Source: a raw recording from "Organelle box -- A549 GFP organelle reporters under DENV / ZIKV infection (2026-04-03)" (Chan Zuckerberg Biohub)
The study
The archive films live A549 human lung adenocarcinoma cells, each well carrying one GFP-tagged organelle marker (LAMP1, NCLN, PNPLA2, RPL36, GOLGA2 or MAP1LC3B), in 3D every 6 hours on a spinning-disk confocal. There are four conditions: two uninfected replicate wells, dengue-infected and Zika-infected.

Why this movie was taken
It is one of 14 uninfected control fields with the GOLGA2 marker (wells A5 and B5; this one is A5), for comparison with dengue (C5) and Zika (D5) wells. Left: GFP-tagged GOLGA2, a Golgi marker, as the archive's maximum projection, which may not span the full cell depth; gamma 0.7, fixed contrast, brightest parts can saturate. Right: label-free phase, one plane. 0.352 µm per pixel. Four frames, at 0, 6, 12 and 18 h after the first; cells can move, divide or detach unseen between them. No channel reports infection, the predicted nucleus and membrane channels are not shown, and bleaching, drift and focus are uncorrected. Fields of one well may overlap and are not independent replicates. The field was not chosen for what it shows.

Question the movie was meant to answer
What do the GOLGA2 signal and the cells look like over 18 h without virus, as a baseline for the infected wells?

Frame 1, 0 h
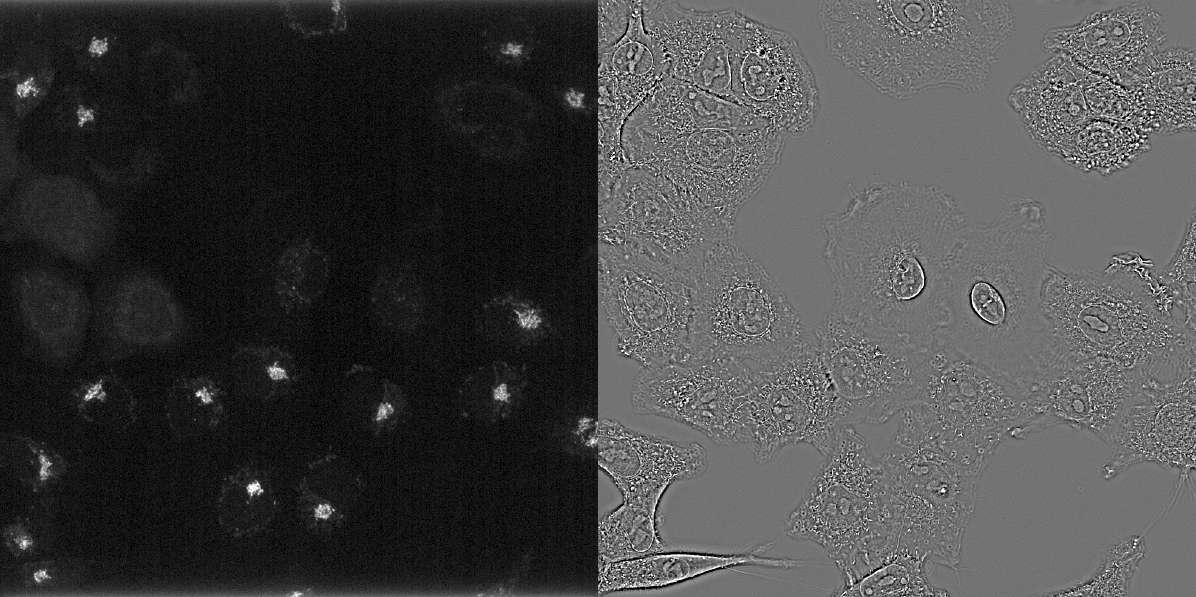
GOLGA2 (GM130) is a peripheral matrix protein on the cis face of the Golgi, where cargo arrives from the ER. Work in other cells shows that it helps tether incoming vesicles and supports the linking of stacks into a ribbon, which dynein gathers along microtubules near the centrosome. The ribbon normally comes apart in mitosis and reassembles afterwards. Dengue and Zika remodel ER membranes and use the secretory route for virion maturation, so these uninfected cells show how much Golgi shape varies without virus.

At the start, most A549 cells hold GOLGA2 in one compact, lobed cluster beside the nucleus, with weaker fragments around the nuclear rim, as expected for an assembled interphase Golgi. The cells lie in flat, granular epithelial patches with open space to spread into, and none is clearly rounded for mitosis.

The population is not uniform. Two very thin, widely spread cells with sharply outlined nuclei carry only faint, scattered perinuclear puncta, suggesting a dispersed Golgi or low tagged-protein level. Several cells at one side show a diffuse haze without a cluster, perhaps from untagged cells' autofluorescence, cytosolic GFP, or a Golgi outside the projected depth. Scattered or missing GOLGA2 therefore cannot by itself indicate infection.

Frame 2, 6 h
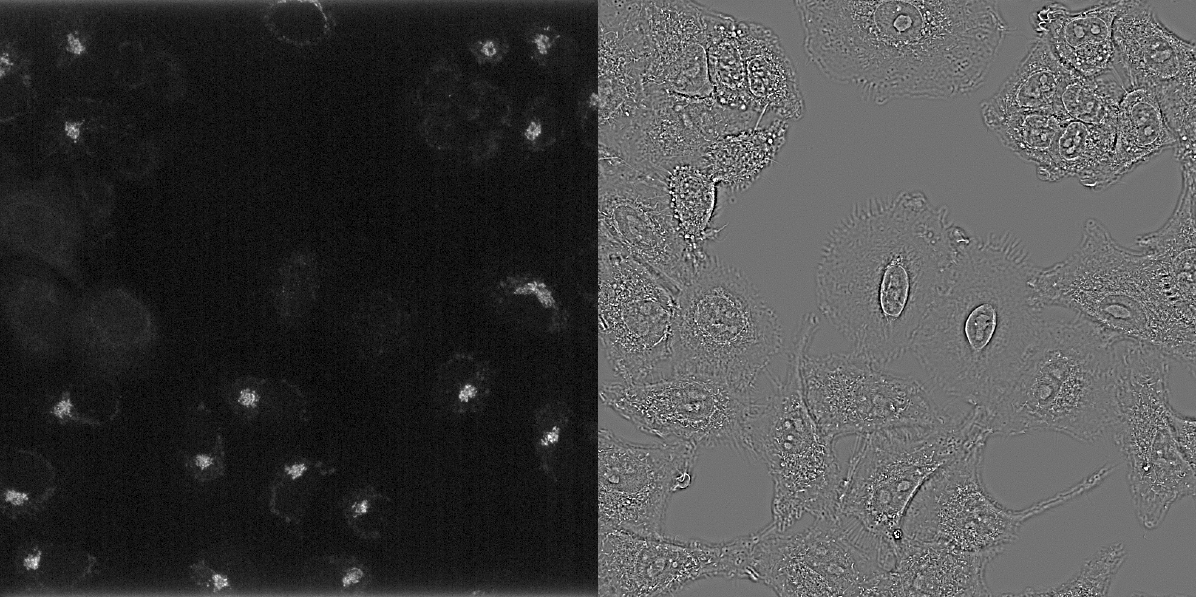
The Golgi stays assembled while the cells around it crawl and change shape, as expected if the ribbon is continually remodelled rather than fixed. Most A549 cells still hold one compact juxtanuclear GOLGA2 cluster, although the lower cells have regrouped and one now extends a long, thin process into open space. In what is probably the same cell beside the thin pair, since it keeps a single elongated nucleolus, a compact cluster has become an arc along the nuclear edge. The large cell at the top, partly outside the field, carries GOLGA2 as a ring around its nucleus that thickens into a bright strand along one flank. Both layouts therefore occur without virus.

Several cells have probably divided unseen. In the patch above the hazy cells, one faint-rimmed nucleus has been replaced by two lying side by side, and where another flat cell lay there are now two small, thick, granular cells pressed together, each with its own faint rim, like daughters that have not yet spread. The opposite upper patch is also more crowded with small cells, though some may have crawled in. No mitotic Golgi was caught. The thin cells remain spread with faint puncta, and the hazy cells still lack clusters, so these look like lasting differences between cells. The haze and puncta are dimmer, which bleaching or focus could explain.

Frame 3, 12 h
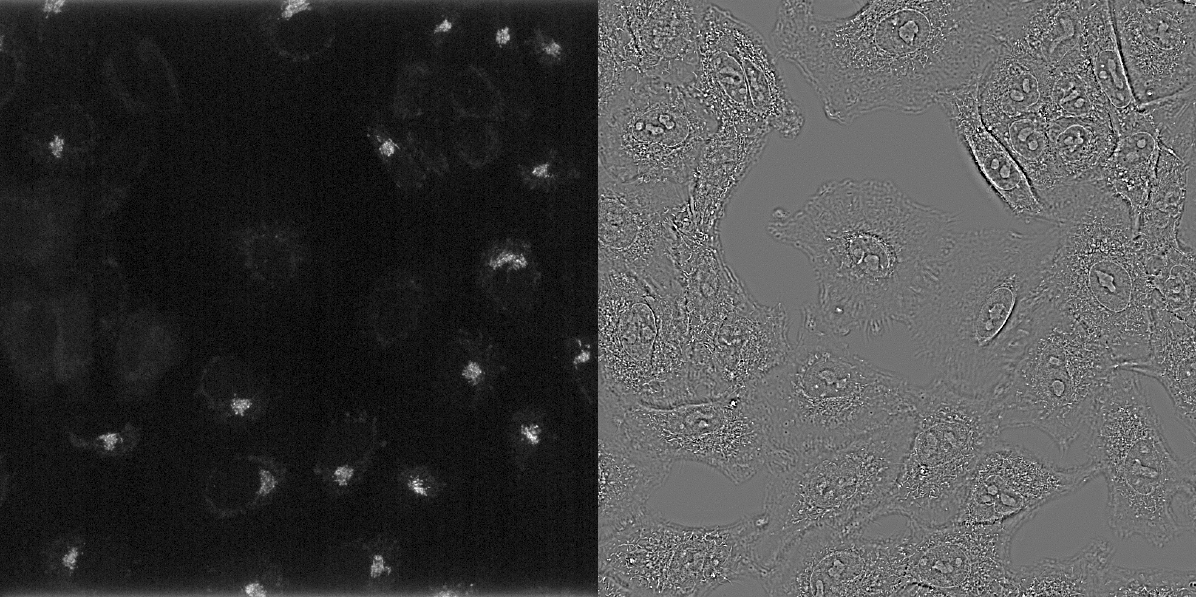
The A549 cells are closing gaps in the sheet by spreading and joining, while their Golgi ribbons stay assembled. The large upper cell now meets the crowded patch, the lower spaces have narrowed, and the cell that had extended a long process now tapers to a short tip near its neighbour. The two thick cells that looked like fresh daughters are no longer raised; flat, elongated cells with faint rims now line that edge of the patch, probably the same pair after spreading. GOLGA2 remains compact beside most nuclei, including in a narrow, elongated cell at the edge of the crowded patch, so a strong change of cell shape need not disperse the Golgi.

The arc-shaped Golgi still caps one side of its nucleus, so this layout can apparently last for hours. The large upper cell carries a bright cluster against one side of its nucleus together with a fainter ring around the rest, which suggests one ribbon reaching around the nuclear edge rather than a dispersed Golgi.

One thin cell has reshaped its lamella and its nucleus looks rounder, yet its GOLGA2 remains faint, scattered puncta. The hazy cells still lack clusters, and no mitotic Golgi is visible.

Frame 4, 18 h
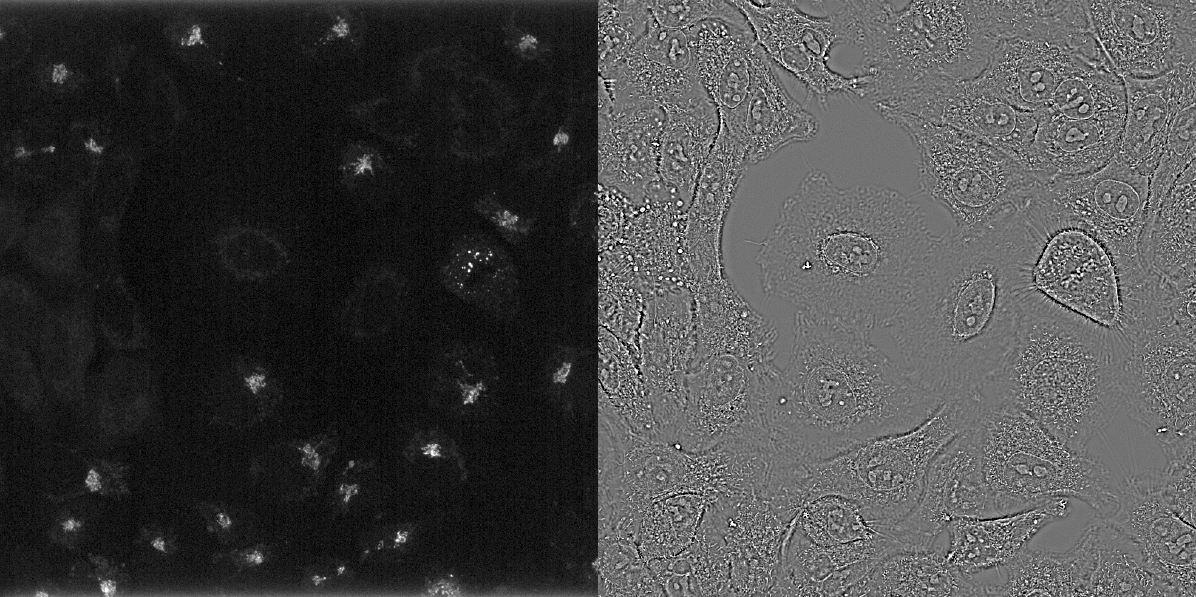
One A549 cell is in mitosis and has dismantled its Golgi. It has pulled in and thickened, leaving spiky retraction fibres still anchored where it had spread. Its nuclear outline and nucleoli are gone, and a bar of dense granules about 14 µm long crosses its middle with clearer zones beside it, which is best read as chromosomes lined up in late prometaphase or metaphase. GOLGA2 is split into bright, separate puncta over a cell-wide haze that is weakest along the bar. The brightest puncta all lie on one side of it and only small ones on the other, though some may sit outside the projected depth. In other cells, CDK1 phosphorylates GM130, which favours importin-alpha binding and so displaces the tether p115 [PMC6754406], and phosphorylated GRASP65 can no longer hold stacks together [PMC9263219], so the Golgi can be shared between daughters. Its position suggests it is the arc-Golgi cell.

Neighbouring cells keep compact or branched clusters, so the dispersal is cell-specific. In the patch above the hazy cells, a nucleus with one cluster has given way to two adjacent nuclei with Golgi pieces placed on either side of their shared border, probably daughters of an unseen division. The lower cells now hold about twelve clusters where there were eight, and smaller ones, consistent with more divisions or crawling in.

The thin cells show mostly a faint nuclear rim, which favours low tagged-protein level or background over a dispersed Golgi. Without virus, therefore, a punctate Golgi can still appear, here from the cell cycle.

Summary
GOLGA2 helps hold Golgi stacks in a ribbon, which dynein gathers near the centrosome in interphase. From 0 to 18 h most labelled A549 cells kept this arrangement, with one compact or lobed cluster beside the nucleus and weaker fragments around the rim. At 0 h the cells formed patches separated by open space. By 6 h some had regrouped, one had extended a long process, one Golgi, probably in a cell followed from 0 h, had become a perinuclear arc, and paired nuclei or small paired cells stood where single ones had been. By 12 h the arc persisted and the cells had narrowed several gaps, while even a narrow, elongated cell kept a compact Golgi. At 18 h one contracted cell with retraction fibres, probably the former arc cell, had lost its nuclear outline and lined up what look like chromosomes in a central plate, with its GOLGA2 in separate puncta over a haze: a cell in prometaphase or metaphase. Some cells never showed a cluster. New nuclear pairs, one of them with its Golgi shared across the border at 18 h, and more, smaller clusters in the lower cells indicate proliferation, although no cell was caught separating into two.

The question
This movie answers the question partly. All four frames show the usual baseline: flat, motile, granular, dividing A549 cells that become more closely packed, most with a compact juxtanuclear GOLGA2 cluster. They also show its normal exceptions: an arc (6 and 12 h), a nuclear rim with or without a cluster, faint puncta or haze, and bright scattered puncta in one mitotic cell (18 h); rounded cells in other control fields show the same puncta. A dispersed or missing signal is therefore not specific to infection, and dispersed cells should be checked in phase for rounding and a chromosome plate. The limits are one field, few cells and 6 h gaps. Fading haze may be bleaching or focus, so brightness is a weak baseline. Rates of division, death or Golgi dispersal cannot be measured, and this movie alone cannot show a viral effect.

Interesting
1. Cluster-free cells with only a faint rim sit together in both upper patches. Broad, faint rims at 0 h become several small rings by 6 and 12 h, matching more nuclei. These could be clones inheriting low tag expression. I am moderately sure of the grouping, less of the inheritance. Lineage tracking with GM130 antibody staining would separate tag loss from Golgi loss.

2. The mitotic cell apparently had an arc-shaped Golgi at 6 and 12 h, and its brightest mitotic puncta lie on one side of the plate. The arc could reflect ribbon loosening or centrosome movement before division, and the puncta an unequal inheritance, or both be coincidence or limited depth. The mitosis is clear; confidence in the rest is low, since this is one cell with uncertain identity. Filming every few minutes through the full depth with DNA, centrosome and cell-cycle reporters would test it.

3. The two thin cells stay widely spread, and the nucleus of one changes from a broad oval at 0 h to a narrow ellipse at 6 h and a rounder outline at 12 and 18 h. Changing actin tension on the nucleus could explain this, and the cells may be senescent. The shape change is clear, the cause a guess. Lamin and actin imaging, myosin inhibition, and p21 or beta-galactosidase staining would help.

